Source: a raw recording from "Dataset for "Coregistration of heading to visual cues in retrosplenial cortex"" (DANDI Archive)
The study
The authors image calcium activity in posterior dysgranular retrosplenial cortex of awake, head-fixed mice inside a round, air-floated chamber with visual cues on its wall. Heading relative to the wall can be changed by a motor, by the mouse's paws, or by turning the mouse. They ask how this cortex aligns the sense of heading with visual landmarks.

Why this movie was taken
It is one of many recordings and was not chosen for what it shows. Female mouse SKKS091 (TITL-GCaMP6s, Slc17a7-Cre) expresses GCaMP6s in excitatory neurons; brightening reports calcium rises from firing. This is the first of two wall-cue sets, in the first rotation block of a motor-turned protocol, lit according to that protocol. However, the logged heading stays at 35-37 degrees throughout this clip; why is not stated. One greyscale two-photon fluorescence panel, 1.36 µm per pixel (about 650 µm across). The clip runs 0-59.6 s in 150 frames, 0.4 s apart, each averaging 4 raw frames (473-1072 of 7550), timed at 10 frames/s as in the paper although the file states about 20. Sideways motion was corrected, but focus shifts remain; bleaching was not corrected. Averaging blurs fast events; contrast is fixed; orientation may be rotated or mirrored; cue positions are unknown.

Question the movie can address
Which cells or regions change brightness, when, and is there any relation to the logged heading?

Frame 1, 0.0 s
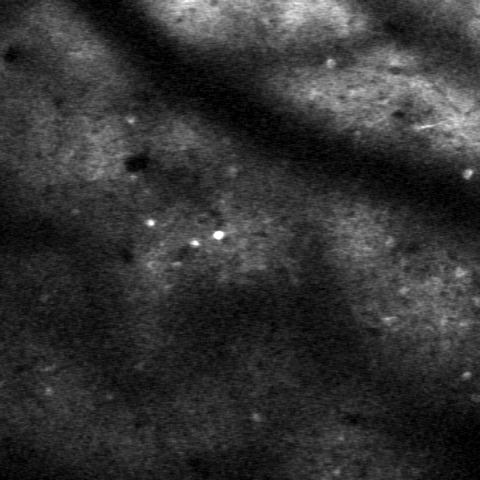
Excitatory neurons of the retrosplenial cortex fill this tissue with GCaMP6s, which brightens when firing lets calcium into the cell. In other work, some of these neurons fire only over a preferred range of headings. They combine an internal sense of direction, updated by vestibular and movement signals relayed through the anterior thalamus, with visual landmark input, so that cues can correct drift. The experiment turns the mouse relative to the wall cues to ask how the two are aligned. Here the logged heading stays near 36 degrees, so the clip can show activity at one heading but cannot map tuning.

At the start, the population looks mostly quiet. Dendrites and axons form a diffuse haze of neuropil, in which small dark spots are probably nuclei that exclude the indicator. Only a few soma-sized bodies stand out: three very bright ones clustered near the centre, and dimmer ones scattered elsewhere. A single frame cannot tell whether these are firing or simply hold high calcium or much indicator. A short bright process beyond the main dark band is probably a dendrite. The broad dark bands are probably shadows of surface blood vessels, and the compact dark hole may be a vessel diving into cortex, so dimness there does not mean silent neurons.

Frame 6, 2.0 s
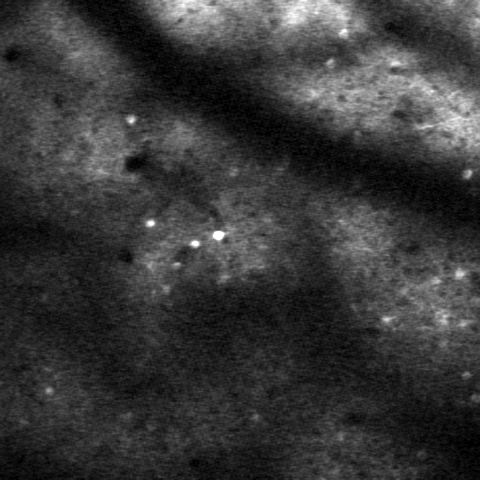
Most of the population stays quiet while the mouse holds one heading, and the clearest candidate for a firing neuron is a soma beyond the main vessel shadow, near the far edge of the tissue. It was barely distinguishable through 1.6 s and stands out at 2.0 s. A burst of spikes could do this, since GCaMP6s rises within a few hundred milliseconds. The neuron beside the compact dark hole and the middle central neuron brighten in the same step, and the neuropil rises by about a tenth, so a few cells may share an input. A small focus shift could contribute, although the pattern of small dark spots keeps its place. A true transient should outlast this frame, because GCaMP6s takes about 0.4-0.65 s to lose half its signal in other mice (PMC4177405).

The brightest central neuron holds nearly steady, which fits sustained firing or high resting fluorescence, though its signal saturates the display. Its two neighbours rise and fall. The dendrite-like process lengthens at 0.4 s, then comes and goes, which changing dendritic calcium or slight tissue movement could produce. With heading constant, none of this can be assigned to turning.

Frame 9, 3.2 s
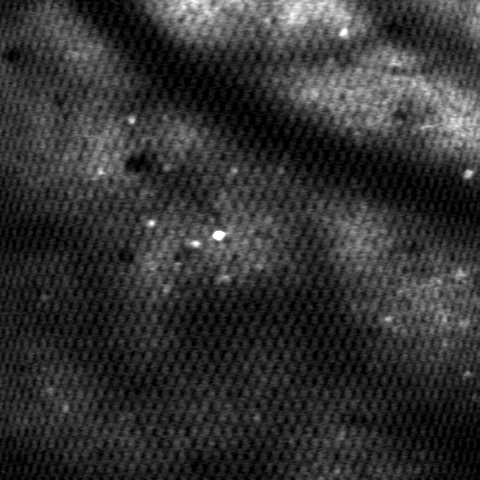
The neuron near the far edge of the tissue now looks like a better candidate for real firing. Its soma stays bright from 2.0 s and is brightest at 2.8-3.2 s, while its nearest neighbour fades. A sustained rise over more than a second fits repeated spikes adding calcium faster than the cell clears it, though a slow drift into focus is still possible.

Elsewhere, small bodies change in both directions: one near the compact dark hole and one far from the main vessel shadow brighten, while the soma beside the hole dims at 3.2 s. Mixed changes could be independent firing. A second dendrite-like process appears near the first at 2.8 s and is lost at 3.2 s, when a lattice-like interference covers the field, so its disappearance may not be real. The small dark spots keep their pattern, which argues against a large focus shift, although one of a few micrometres could go unnoticed.

The brightest central neuron holds steady, but its signal is saturated. Since heading is unchanged, any firing here more likely reflects ongoing activity than a response to rotation.

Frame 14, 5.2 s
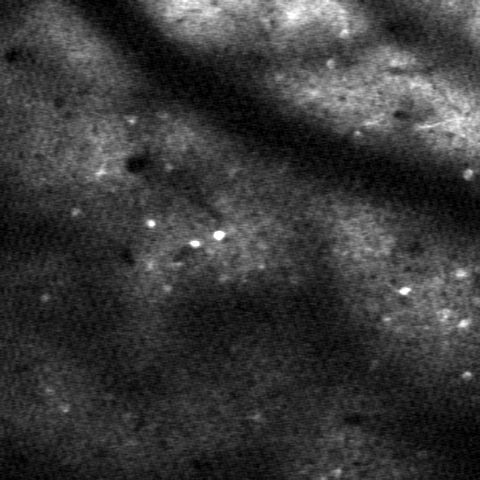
Several excitatory neurons now probably burst together, the clearest in the neuropil patch on the near side of the main vessel shadow. There, a soma that was barely distinguishable until 4.4 s becomes visible at 4.8 s and is bright at 5.2 s, a rise steep enough for several spikes loading calcium faster than the cell can clear it. The interference had largely gone by 4.8 s, so it does not explain the last step. At 5.2 s a second soma in the patch, toward its outer edge, about doubles. Cells by the compact dark hole and at the vessel-shadow margin also brighten, and the neuropil rises by nearly a tenth. Input shared across the tissue could do this. A focus shift is less likely, since the small dark spots keep their pattern, though a slight one could add to it. Another soma in the same patch has faded since 4.0 s, so not every cell joins.

The far-edge neuron dims after 3.6 s and stays faint at 5.2 s. Its rise and second-scale fall fit a GCaMP6s transient, strengthening the earlier reading. The active set changes while logged heading does not, so a change of heading cannot explain it.

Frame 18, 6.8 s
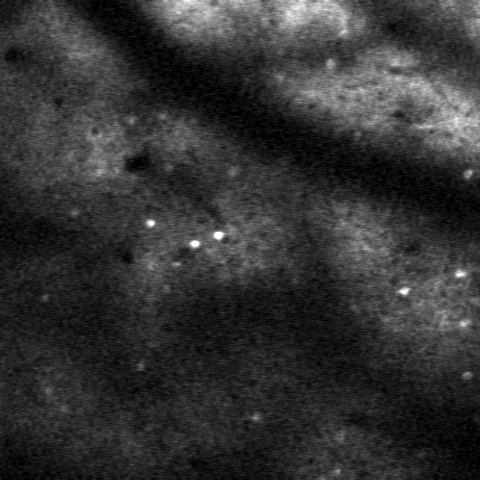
Excitatory neurons in the patch on the near side of the main vessel shadow diverge after their shared rise. The soma that rose most steeply at 5.2 s stays bright to 6.4 s and only begins to dim at 6.8 s, so it probably keeps firing. The soma closest to the shadow dims at 5.6 s, then brightens and is strongest at 6.4-6.8 s. A neighbour farther from the shadow fades over the same period, and two fainter ones nearly merge into the neuropil. Renewed spiking in some cells while calcium is cleared from the others would produce this, and a fall over a second or more suits GCaMP6s decay.

A change of depth could also exchange structures without any firing, and the dendrite-like process weakens slightly by 6.8 s. However, the wider pattern of small dark spots holds, so any shift is small.

The three brightest central neurons remain bright, still consistent with tonic firing or high resting fluorescence. The neuropil settles back after 5.2 s with no further common surge, and the unchanged heading cannot explain the cell-to-cell differences.

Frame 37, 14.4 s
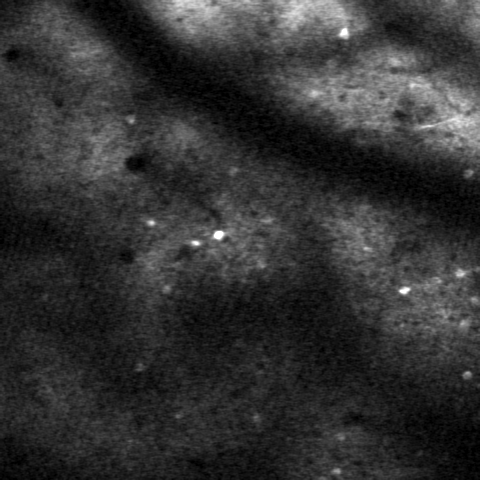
A neuron near the far edge of the tissue, beyond the main vessel shadow and at the position of the one flagged earlier, now gives the strongest evidence of sustained firing. Its soma is faint at 6.8 s, brightens sharply at 7.2 s, is bright by 7.6 s and is still bright at 14.4 s. Holding for about seven seconds requires repeated spiking, since one GCaMP6s transient would largely have decayed. It also stays bright while the dendrite-like process fades and returns, so focus alone is a weaker explanation. In the near-side patch, the soma that burst at 5.2 s fades by 9.6 s and brightens again sharply at 10.8 s, as a second burst would.

Two of the three brightest central neurons decline over about two seconds and are clearly dimmer by 12.4 s, so they are not uniformly steady. Falling firing followed by calcium clearance fits this gradual loss. Interference adds uncertainty at 12.4-13.6 s, and a slight depth shift remains possible, although the small dark spots do not rearrange. The third may look constant only because its signal is saturated.

Logged heading stays fixed, so these changes cannot be assigned to rotation.

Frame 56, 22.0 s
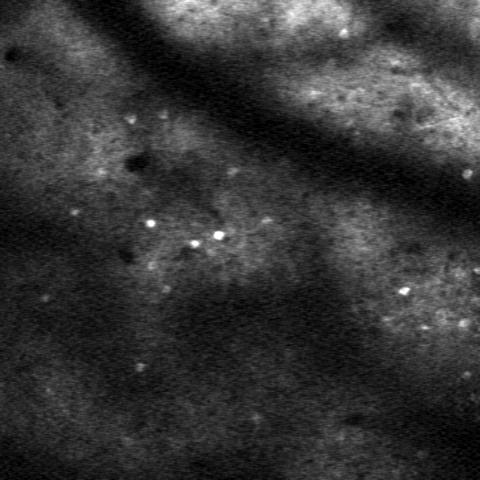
The neuron near the far edge of the tissue probably pauses and fires again, letting its calcium fall and refill. Its soma stays bright through 16.8 s and falls over about two seconds to half by 18.8 s. It jumps back nearly to its earlier level at 20.4 s, then drops again at 21.6-22.0 s. The gradual first fall fits GCaMP6s decay. The dendrite-like process on the same side of the main vessel shadow stays visible across that fall, so focus alone explains it less well.

At 20.4 s, in the same step, several somata around the compact dark hole emerge or brighten, and most are still visible at 22.0 s. Neurons receiving shared input would do this, and the small dark spots around the hole keep their positions, which makes a depth change less likely. The neuropil does not surge with them, so the event stays within a few cells.

One of the central neurons that had dimmed fluctuates and is bright again at 22.0 s, so its earlier dimming was not a lasting loss of activity. In the near-side patch, the soma that burst earlier fades from 18.8 s and brightens sharply again at 22.0 s. With heading fixed, these exchanges say nothing about directional tuning.

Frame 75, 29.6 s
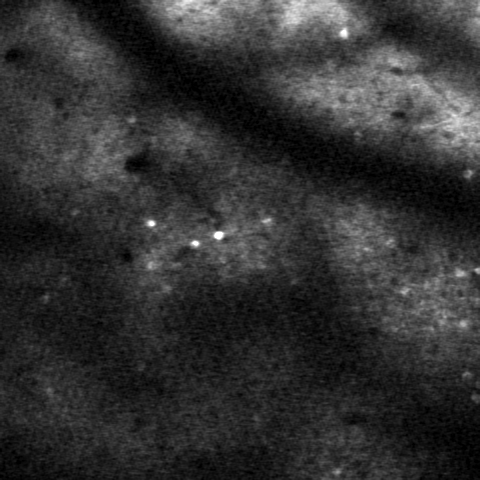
Two excitatory neurons in the patch on the near side of the main vessel shadow now peak in sequence, probably as separate bursts. One soma is strongest at 23.6-25.2 s, falls by half over the next 1.2 s as GCaMP6s decay would allow, partly recovers at 26.8-27.2 s and then fades. Its neighbour, faint until 24.0 s, is bright by 25.6 s and outlasts it, dimming only after 28.4 s. A third soma near the edge of the field rises and falls with the neighbour. A thin process appears between the first two at 24.4-27.2 s and may be a dendrite loading calcium as spikes spread back into it.

The brightest central neuron, steady until now, also dims. It falls over about a second to a clearly weaker, round soma at 25.6-26.8 s and returns in one step at 27.2 s. Its two bright neighbours do not dip with it, so a pause in its firing followed by a new burst explains this better than a shift of the tissue. Its brightness is therefore not just excess indicator.

The far-edge neuron is bright again by 23.6 s and holds, so its earlier fall was a pause. Somata around the compact dark hole fade gradually, as calcium clearance would. Heading remains fixed.

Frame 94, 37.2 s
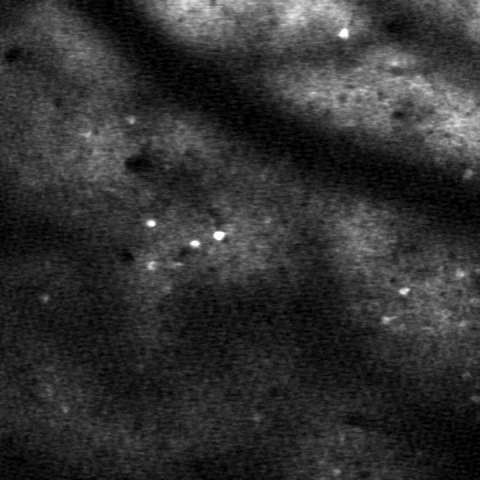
Several excitatory neurons in the patch on the near side of the main vessel shadow probably fire close together around 34.8-35.6 s. One soma grows from 33.2 s, stands out at 34.8 s with a short process and lasts to 37.2 s. The soma nearest the shadow brightens at 34.8 s, peaks at 35.6 s and fades over the next 1.6 s, as a burst and calcium clearance would. A third, already visible at 30.8 s, dims at 35.2 s and then climbs steadily to 37.2 s. Different spike trains in neighbouring cells would produce these time courses. The dendrite-like process beyond the shadow nearly vanishes by 37.2 s, so a slight depth change may contribute.

Next to the central trio, another soma brightens over three steps to a peak at 36.0 s and begins to fade by 37.2 s, as a burst would. A small elongated body beside it appears at the same time, perhaps its dendrite.

The far-edge neuron fluctuates but stays visible, consistent with continued firing. The neuropil shows no sustained general surge, and heading stays fixed, so turning explains none of this.

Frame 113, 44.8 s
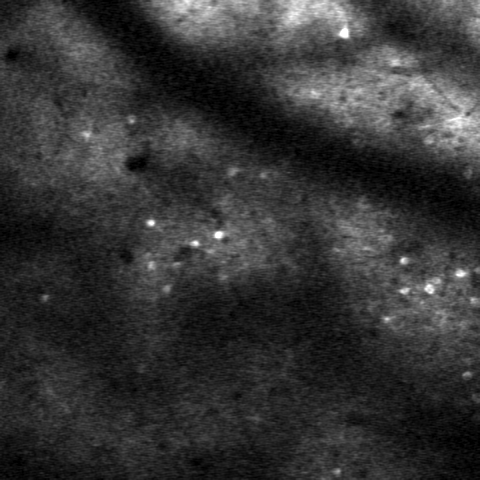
Several excitatory neurons in the patch on the near side of the main vessel shadow probably fire in a staggered sequence, the busiest local activity so far. A soma close to the edge of the field jumps at 41.6 s and fades over the next three seconds. A ring-like soma stands out at 42.4 s and has partly faded by 44.8 s. Another emerges at 43.6 s and is brighter at 44.8 s, while a small cluster of ring-like somata, faint at 42.4 s, also brightens. The rings fit GCaMP6s filling cytoplasm but not the nucleus. The formerly brightest soma here dims from 42.8 s, so activity shifts between cells rather than rising in all of them. Steep rises followed by slower falls fit firing and calcium clearance better than a depth shift, which should make cells vanish as abruptly as they appear.

The far-edge neuron dips at 38.4-39.6 s and recovers by 40.8 s, and one smaller central neuron falls over the same period and stays low. The brightest central neuron does not dip with them, so shared tissue motion is not needed. Interference from 39.2 to about 41 s adds uncertainty. Heading stays fixed, so turning does not explain the sequence.

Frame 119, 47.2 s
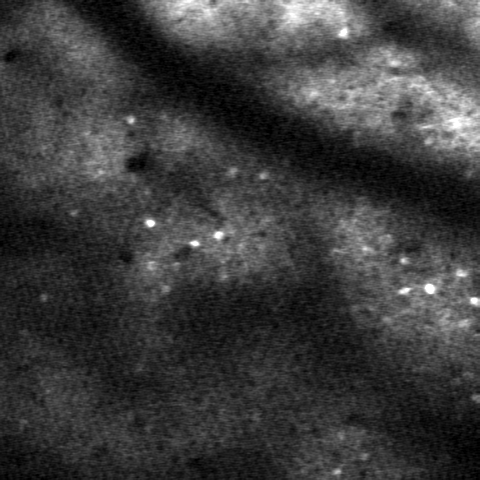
One excitatory neuron in the patch on the near side of the main vessel shadow now probably fires a strong, sustained burst. Its soma is still ring-like at 44.8 s, brightens further by 45.6 s and holds through 46.8 s, longer than a few spikes would usually sustain. Its dark nuclear centre fills in, probably because the signal saturates the display. A neuron at the patch's outer edge also brightens by 45.6 s and stays bright, while two others nearer the shadow fade, as calcium clearance would produce.

The far-edge neuron and the brightest central neuron decline step by step from 46.0 to 46.8 s, while the small dark spots do not move. A shared lull in firing fits this gradual loss better than tissue motion. At 47.2 s the neuropil then rises by about a tenth across the whole tissue, both of these neurons recover, and a patch soma that had faded more than doubles. The bursting neuron instead begins to dim in this step, so the change is not a uniform gain in brightness. This looks like the start of a population event. Heading stays fixed, so rotation does not explain it.

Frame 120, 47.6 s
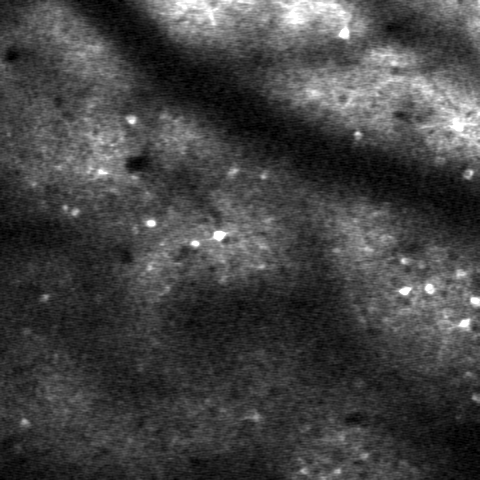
The excitatory population probably fires together in a brief, widespread event. The neuropil, already up at 47.2 s, reaches about a fifth above its earlier level at 47.6 s, rising in every part of the tissue. Within the same 0.4 s step, ring-like somata appear at both margins of the main vessel shadow, other somata emerge around the compact dark hole and in distant dim tissue, and fine processes radiate from a bright soma beyond the shadow. The brightest central neuron becomes angular and shows a thin process reaching toward its neighbour, probably a dendrite loaded with calcium by back-spreading spikes.

A movement of the brain is the main rival. The small dark spots keep their positions and pattern, and they look sharper because the tissue around them brightens, so a large depth shift is unlikely, although one of a few micrometres cannot be excluded. The shadow itself brightens far less than the tissue, so stray light from the chamber is not the main cause.

Not every cell joins. In the near-side patch a soma at the outer part brightens strongly, while the neuron that burst at 45.6 s keeps dimming, as it would if it were clearing calcium. The mouse's movement or arousal could recruit so many cells at once, but neither is recorded here. Heading remains fixed.

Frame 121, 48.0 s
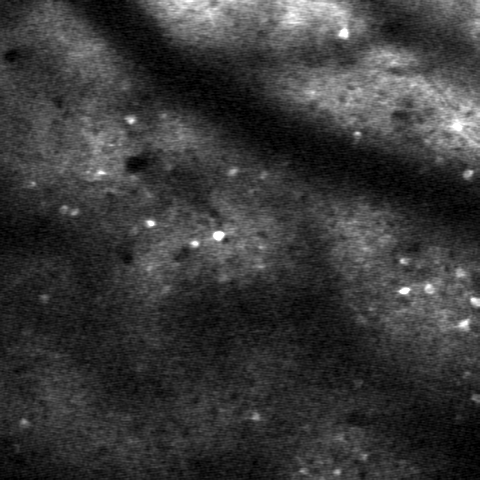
The population event is already ebbing in the neuropil, while the somata it recruited still hold calcium. Within 0.4 s the neuropil loses most of its extra brightness, yet the somata at the vessel-shadow margins, the neuron beside the compact dark hole and the outer-patch soma keep most or all of theirs. The bright soma beyond the shadow even gains, while losing much of its radiating arbor. Somatic persistence fits GCaMP6s, which takes roughly half a second to lose half its signal in other mice (PMC4177405), and thin dendrites and axons may clear calcium sooner than cell bodies.

The neuropil falls somewhat faster than that decay usually allows, and the brightest central neuron loses its angular outline and thin process in the same step. A slight, brief displacement of the cortex may therefore have added to the flash. The small dark spots still keep their pattern, so it does not explain the cells that appeared.

In the near-side patch, the neuron that burst at 45.6 s dims further while its closest bright neighbour stays bright, as falling calcium in one cell and continued firing in the other would give. Heading stays fixed, so turning is not the cause.

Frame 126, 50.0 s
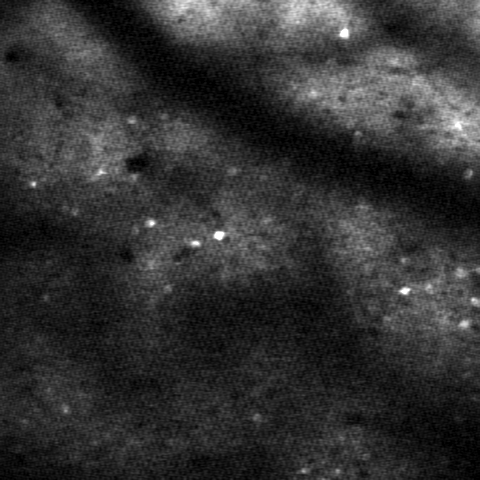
Calcium is probably being cleared from several excitatory neurons that brightened together at 47.6 s. The somata at both margins of the main vessel shadow, the neuron beside the compact dark hole and several cells in the near-side patch dim over about two seconds. That gradual decline fits GCaMP6s decay, while the small dark spots keep their pattern, so it supports a shared burst of firing at 47.6 s. Slow settling of the tissue could still produce some of the fade. The neuron that burst at 45.6 s is also fading, with a half-time of about a second. Interference returns by 50.0 s, but much of the dimming precedes it.

Activity is not falling everywhere. The brightest soma in the near-side patch, the far-edge neuron and the brightest central neuron hold, fitting continued firing or high resting fluorescence. A small body farther out from the dark hole brightens sharply at 49.6 s, and another emerges in distant dim tissue by 48.8 s; either could be newly firing. Heading stays fixed, so rotation does not explain these differences.

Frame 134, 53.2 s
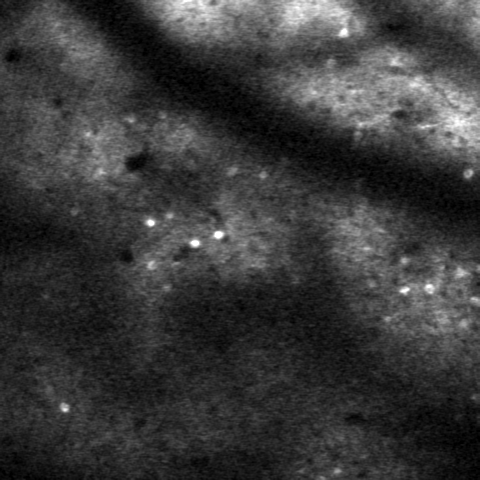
Excitatory neurons probably begin a second shared event, after two have started bursts of their own. In distant dim tissue, a soma that had been growing since 48.8 s brightens sharply at 51.6 s and remains visible with some fluctuation, as a GCaMP6s transient would. The neuron beside the compact dark hole jumps in the same step. In the near-side patch, a ring-like soma beside the brightest one is dim through 51.6 s, brightens by 52.0 s and keeps rising to 53.2 s, while the brightest soma fades by 52.8 s and the outer-patch neuron also dims. Then at 53.2 s the neuropil rises by nearly a tenth across the tissue and several somata near the shadow margin and elsewhere brighten with it, a smaller version of the event at 47.6 s.

Some tissue movement is still possible. The far-edge neuron nearly disappears at 52.8 s and partly returns 0.4 s later, too abrupt for calcium clearance alone, and a second segment of the dendrite-like process appears at 53.2 s. However, the small dark spots around them do not shift. The margin soma that had dimmed after 47.6 s is a crisp ring again, which renewed firing would also explain.

With heading fixed, rotation explains none of this.

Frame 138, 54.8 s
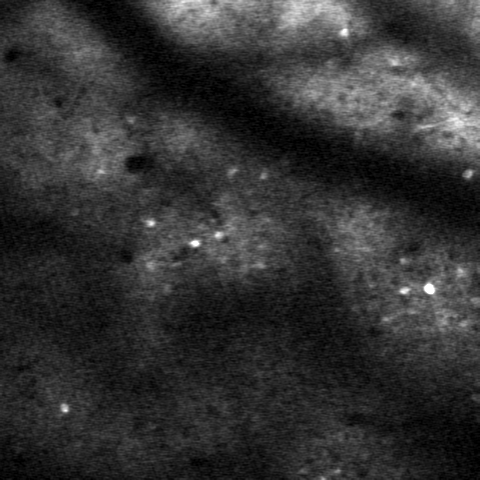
One excitatory neuron in the near-side patch now gives a particularly strong sign of a burst, probably the ring-like soma that had begun brightening at 52.0 s. Between 53.2 and 53.6 s its rim and dark centre become one intense body, and it stays that way to 54.8 s. Several closely spaced spikes could raise calcium this quickly, with slow GCaMP6s decay or continued firing sustaining the signal. The filled centre is probably display saturation. The neuropil is still raised at 53.6 s, and a soma near the shadow margin brightens in the same step, so this burst falls within a modest shared event. By 54.8 s the neuropil has returned to its usual level.

The brightest central neuron begins a clear decline, losing about a third of its signal between 54.0 and 54.8 s. Its middle neighbour holds while the third central neuron dips, so a uniform loss of signal does not explain it, and calcium clearance after prolonged firing would. The soma at the vessel-shadow margin peaks at 54.0 s with a partly filled ring and then dims, as a short burst would, although a slight focus shift could add to this. Heading stays fixed, so rotation does not explain the burst.

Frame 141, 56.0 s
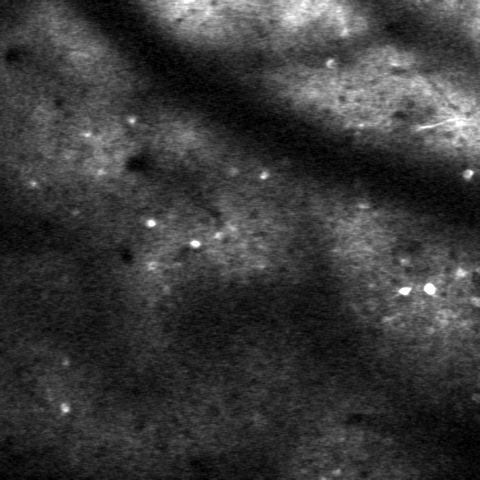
Another shared burst probably runs through the excitatory population. At 55.6-56.0 s somata around and beyond the compact dark hole, at the vessel-shadow margins and near the far edge brighten within one or two steps. The dendrite-like process brightens too, and the neuropil rises slightly across the tissue, much less than at 47.6 s. The small dark spots keep their pattern, so firing explains this better than a change of depth. The far-edge neuron does the opposite, fading since 54.8 s to leave a thin process while a different soma nearby becomes a crisp ring. That exchange could reflect separate firing or a slight local shift.

The bursting neuron in the near-side patch still carries a high calcium load, staying intense from 53.6 to 56.0 s, although saturation would hide partial decay. Its nearest bright neighbour dims at 55.2 s, then brightens over the next two steps, as a few spikes adding calcium would produce.

The brightest central neuron keeps dimming and is at about half its 54.0 s level, while its two neighbours are bright. It has probably stopped or slowed its firing, letting calcium clear with a half-time of roughly a second. Heading stays fixed.

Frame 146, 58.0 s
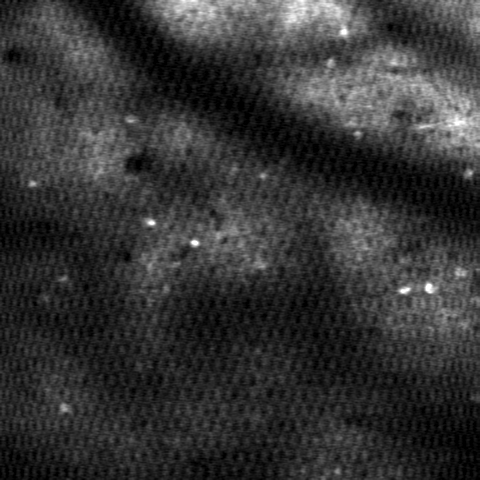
Many neurons that brightened at 55.6-56.0 s are probably clearing calcium, and the bursting neuron in the near-side patch begins to do so as well. Somata beyond the compact dark hole and at the shadow margins peak at 56.0-56.8 s and fade over about two seconds, with half-times near a second, and the neuropil settles back with them. Firing followed by GCaMP6s decay gives this pattern of steep rise and slower fall. The bursting soma is still one intense body at 56.4 s, but shrinks and becomes notched by 57.6-58.0 s, as a saturated signal would when it starts to fall. Its neighbour stays bright until 57.6 s with little further rise.

The far-edge neuron reappears in one step at 56.8 s with a short process, while the ring-like soma near it dims slowly. A new burst would do this, though a slight local shift remains possible. Another margin soma jumps at 57.6 s and has begun to fade by 58.0 s, probably a burst of its own. The brightest central neuron is now down to about a third of its earlier signal, while its two neighbours stay bright. Interference from 56.8 s makes the faintest cells unreliable. Heading stays fixed.

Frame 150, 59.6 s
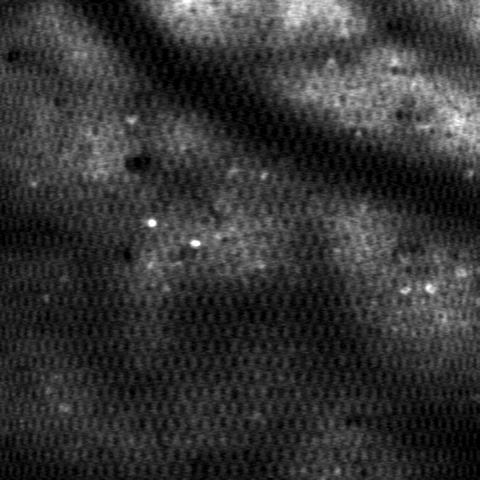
Two neighbouring excitatory neurons in the near-side patch, the bursting cell and its nearest bright neighbour, are probably both clearing calcium as the clip ends. They are intense at 58.0-58.4 s, dim through 58.8-59.2 s and are ring-like at 59.6 s, as falling cytoplasmic signal would make the nuclei visible again. A decline over about a second fits GCaMP6s decay, and a third soma in the patch holds steady.

The far-edge neuron fades step by step and is nearly lost by 59.2 s, a fall over about 1.6 s that clearance would also produce. A margin soma dims as well. The brightest central neuron is nearly invisible, completing a decline that began around 54 s, while its two neighbours stay bright, so it has probably stopped firing. A slight drift in depth could add to these losses, and interference blurs the faint cells, but no wider rearrangement of the small dark spots can be made out.

Throughout the clip, individual cells probably fire in bursts at one heading, and at 47.6 s and more weakly at 53.2-53.6 and 56.0 s many brighten together. This activity neither requires a heading change nor reveals directional tuning.

